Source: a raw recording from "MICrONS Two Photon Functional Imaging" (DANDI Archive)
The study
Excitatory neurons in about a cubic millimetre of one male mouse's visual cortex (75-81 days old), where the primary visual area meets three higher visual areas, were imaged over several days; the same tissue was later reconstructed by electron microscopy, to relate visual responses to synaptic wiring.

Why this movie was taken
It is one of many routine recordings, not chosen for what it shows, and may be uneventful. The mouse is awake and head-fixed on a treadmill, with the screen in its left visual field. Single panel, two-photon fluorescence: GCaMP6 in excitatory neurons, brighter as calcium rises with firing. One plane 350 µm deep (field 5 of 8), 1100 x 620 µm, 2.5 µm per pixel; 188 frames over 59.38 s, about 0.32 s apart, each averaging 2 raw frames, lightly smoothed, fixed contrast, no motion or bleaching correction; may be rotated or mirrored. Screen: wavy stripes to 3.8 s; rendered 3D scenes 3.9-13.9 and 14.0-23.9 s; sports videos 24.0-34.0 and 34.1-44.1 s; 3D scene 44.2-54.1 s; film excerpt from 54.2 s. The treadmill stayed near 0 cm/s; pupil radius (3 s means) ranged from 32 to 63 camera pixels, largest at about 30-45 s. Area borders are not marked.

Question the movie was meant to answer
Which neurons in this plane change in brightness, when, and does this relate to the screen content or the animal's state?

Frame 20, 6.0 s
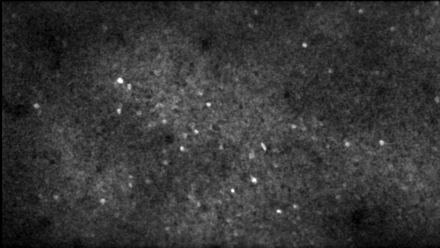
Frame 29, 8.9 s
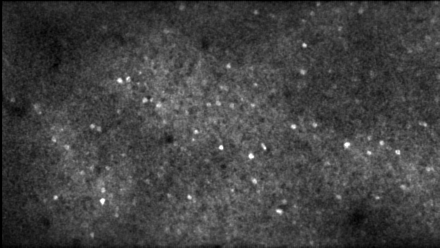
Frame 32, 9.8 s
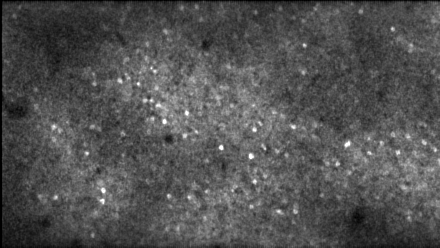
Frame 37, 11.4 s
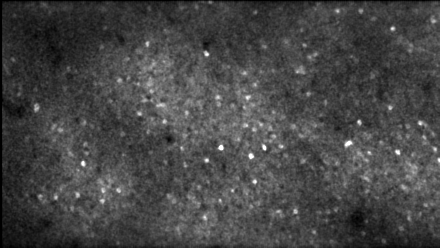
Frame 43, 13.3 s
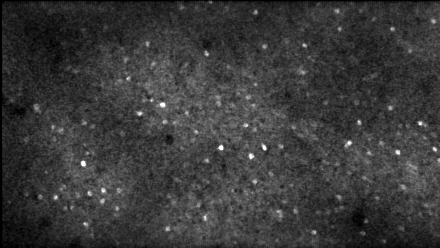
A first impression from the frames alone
The network answers a change of video category but hardly answers a new clip of the same category. Seen: the active set turns over sharply within about 0.5-0.8 s at all four switches where the type of content changes (stripes to 3D at 3.9 s, 3D to sports at 24.0 s, sports to 3D at 44.2 s, 3D to film at 54.1 s). It barely changes at the two switches within a category (3D to 3D at 14.0 s, sports to sports at 34.1 s). The notes list these as four effective and two ineffective switches without drawing out this split. Known: visual cortex adapts to recent stimulus statistics and often responds more to a change in them. Inference: neurons may be adapted to the contrast, spatial frequency or motion statistics shared within a category, so only a change of statistics gives a population onset response. With six switches the perfect split could be chance, and luminance or contrast steps could differ by chance too.

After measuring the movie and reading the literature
No general rule that video category drives responses
In this minute of recording, the pattern of active neurons changed more at all four switches between kinds of video than at both switches within a kind, but 22 further switches in other recordings of the same mouse show no clear sign of such a rule.

The first reader saw neurons in this plane change sharply at four switches between kinds of video and barely at two switches within a kind, and proposed adaptation to statistics shared within a category. The deciding test of that cause, matching luminance, contrast and motion steps, cannot be run without the stimulus video. What can be tested is whether the split recurs.

In this movie it is partly there. Across 546 bright spots, the active pattern changed more at 4 of 4 between-category switches (0.27-0.53) than at 2 of 2 within-category ones (0.08, 0.18), and adjusting for earlier brightness leaves this order. But it is a change in which cells are active, not in how many join. Sports-to-sports recruits more cells than 3 of the 4 "effective" switches, although that rise began before the switch. Stripes-to-3D gives 8-10 onsets per step against a median of 7, so 3 of 4 between switches show a clear burst and 1 of 2 within switches is plainly silent. Comparable turnovers occur mid-clip.

The same mouse's other recordings do not carry the rule. A perfect split on pattern change holds in 2 of 4 testable movies, and on each of the other four measures in 1 of 4. Pooled, 14 between and 8 within switches do not differ in pattern change (0.261 vs 0.252), cells rising (0.068 vs 0.069) or onset rate (0.0203 vs 0.0190). The same measures do pick up the visible bursts in this movie. The sample is small: the interval for pattern change (AUC 0.59, 0.31-0.83) allows a moderate effect. Results on the other side are a trend in pattern change when this movie is included (p=0.07), one permutation p of 0.029 among seven settings, and a larger brightness rise at between switches (p=0.04 with this movie, 0.15 without), whose replicate trend vanishes after adjustment.

My reading, an inference, is that each response depends on the particular clips and on ongoing activity, and that six switches in one 59 s excerpt happened largely to sort by category (1 in 15 by chance). Drift, repeated frames and saturation do not explain it. The claim covers only these six planes of one mouse.

The source paper describes the clip categories but, in passages read, makes no such comparison. Nearest opened work: human film cuts at event boundaries versus matched cuts, and pattern-specific contrast adaptation in mouse primary visual cortex. Nothing is left as an established new finding.

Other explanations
1. Adaptation to statistics shared within a category (first reader). Predicts a between>within difference elsewhere; none detected in 14 vs 8 replicate switches, but power is low. Mechanism untested. About 10%.

2. Low-level luminance, contrast or motion steps that happened to be larger at this movie's between switches. Compatible with the data, part of the best explanation, untestable without the stimulus video.

3. Calcium decay and ongoing activity. At 13.95 s activity was falling and at 34.05 s already rising. Adjusting for prior level and slope does not remove the main-movie pattern split, so this is not the whole account; it does remove the replicate brightness trend.

4. Arousal. Pupil varied (record), and one quiet-period switch (3D>film, rec_15988232) had almost no onsets (0.0005). Fine pupil and eye traces were not available; untested.

5. Processing. Motion is at most 0.4 px, no repeated frames, about 0.05% of pixels saturated, and no loss of mean brightness in main. Two-frame averaging, 0.6 px smoothing and display gamma (undone only approximately) blur timing and clip peaks equally at both switch types, so they are unlikely to create the split. Excerpting is the serious issue: one 59 s excerpt with six switches can show a chance split.

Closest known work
Nearest opened: PMC10203305 (passages). Human intracranial recordings; film cuts evoke widespread responses, and cuts at event boundaries differ from continuity cuts matched for low-level features. Same: response to a cut depends on how much changes. Differs: humans, semantic events, low-level matching.

PMC3789212 (opened, passages): contrast adaptation in mouse V1 is stronger when the adapting grating has the cell's preferred spatial and temporal frequency. This is the proposed mechanism; it used single-unit recording and gratings, not video clips.

PMC11981942 (opened, passages): model trained on natural videos predicts other stimulus domains in mouse visual cortex; no clip-switch comparison in passages read.

PMC11452179 and PMC9981605: abstract openings only, not opened; retinal signal of visual context change, and expectation violation in mouse V1.

Left as new: nothing established. A category rule at clip switches in mouse cortex was not found in print in these searches, but is not supported here either.

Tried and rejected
Correlation distance, cells rising or falling, rms change, crude deconvolution (decay 0.7, 0.8, 0.9), mean brightness, onset counts; four window sets; ranks against mid-clip times; within-movie permutation; natural-only switches; adjustment for prior brightness and slope; bootstrap intervals.

Lowest replicate permutation p seen was 0.144 (mean brightness, 2 s window); a check's output was cut after the seventh setting, and the natural-only lines were rerun in a check (11 vs 8 replicates: pattern change 0.245 vs 0.252, p=0.72). No multiple-comparison correction. Switches at 59 s were too late to use. Not run because data were lacking: matching of luminance, contrast and motion steps; eye movement; fine pupil.

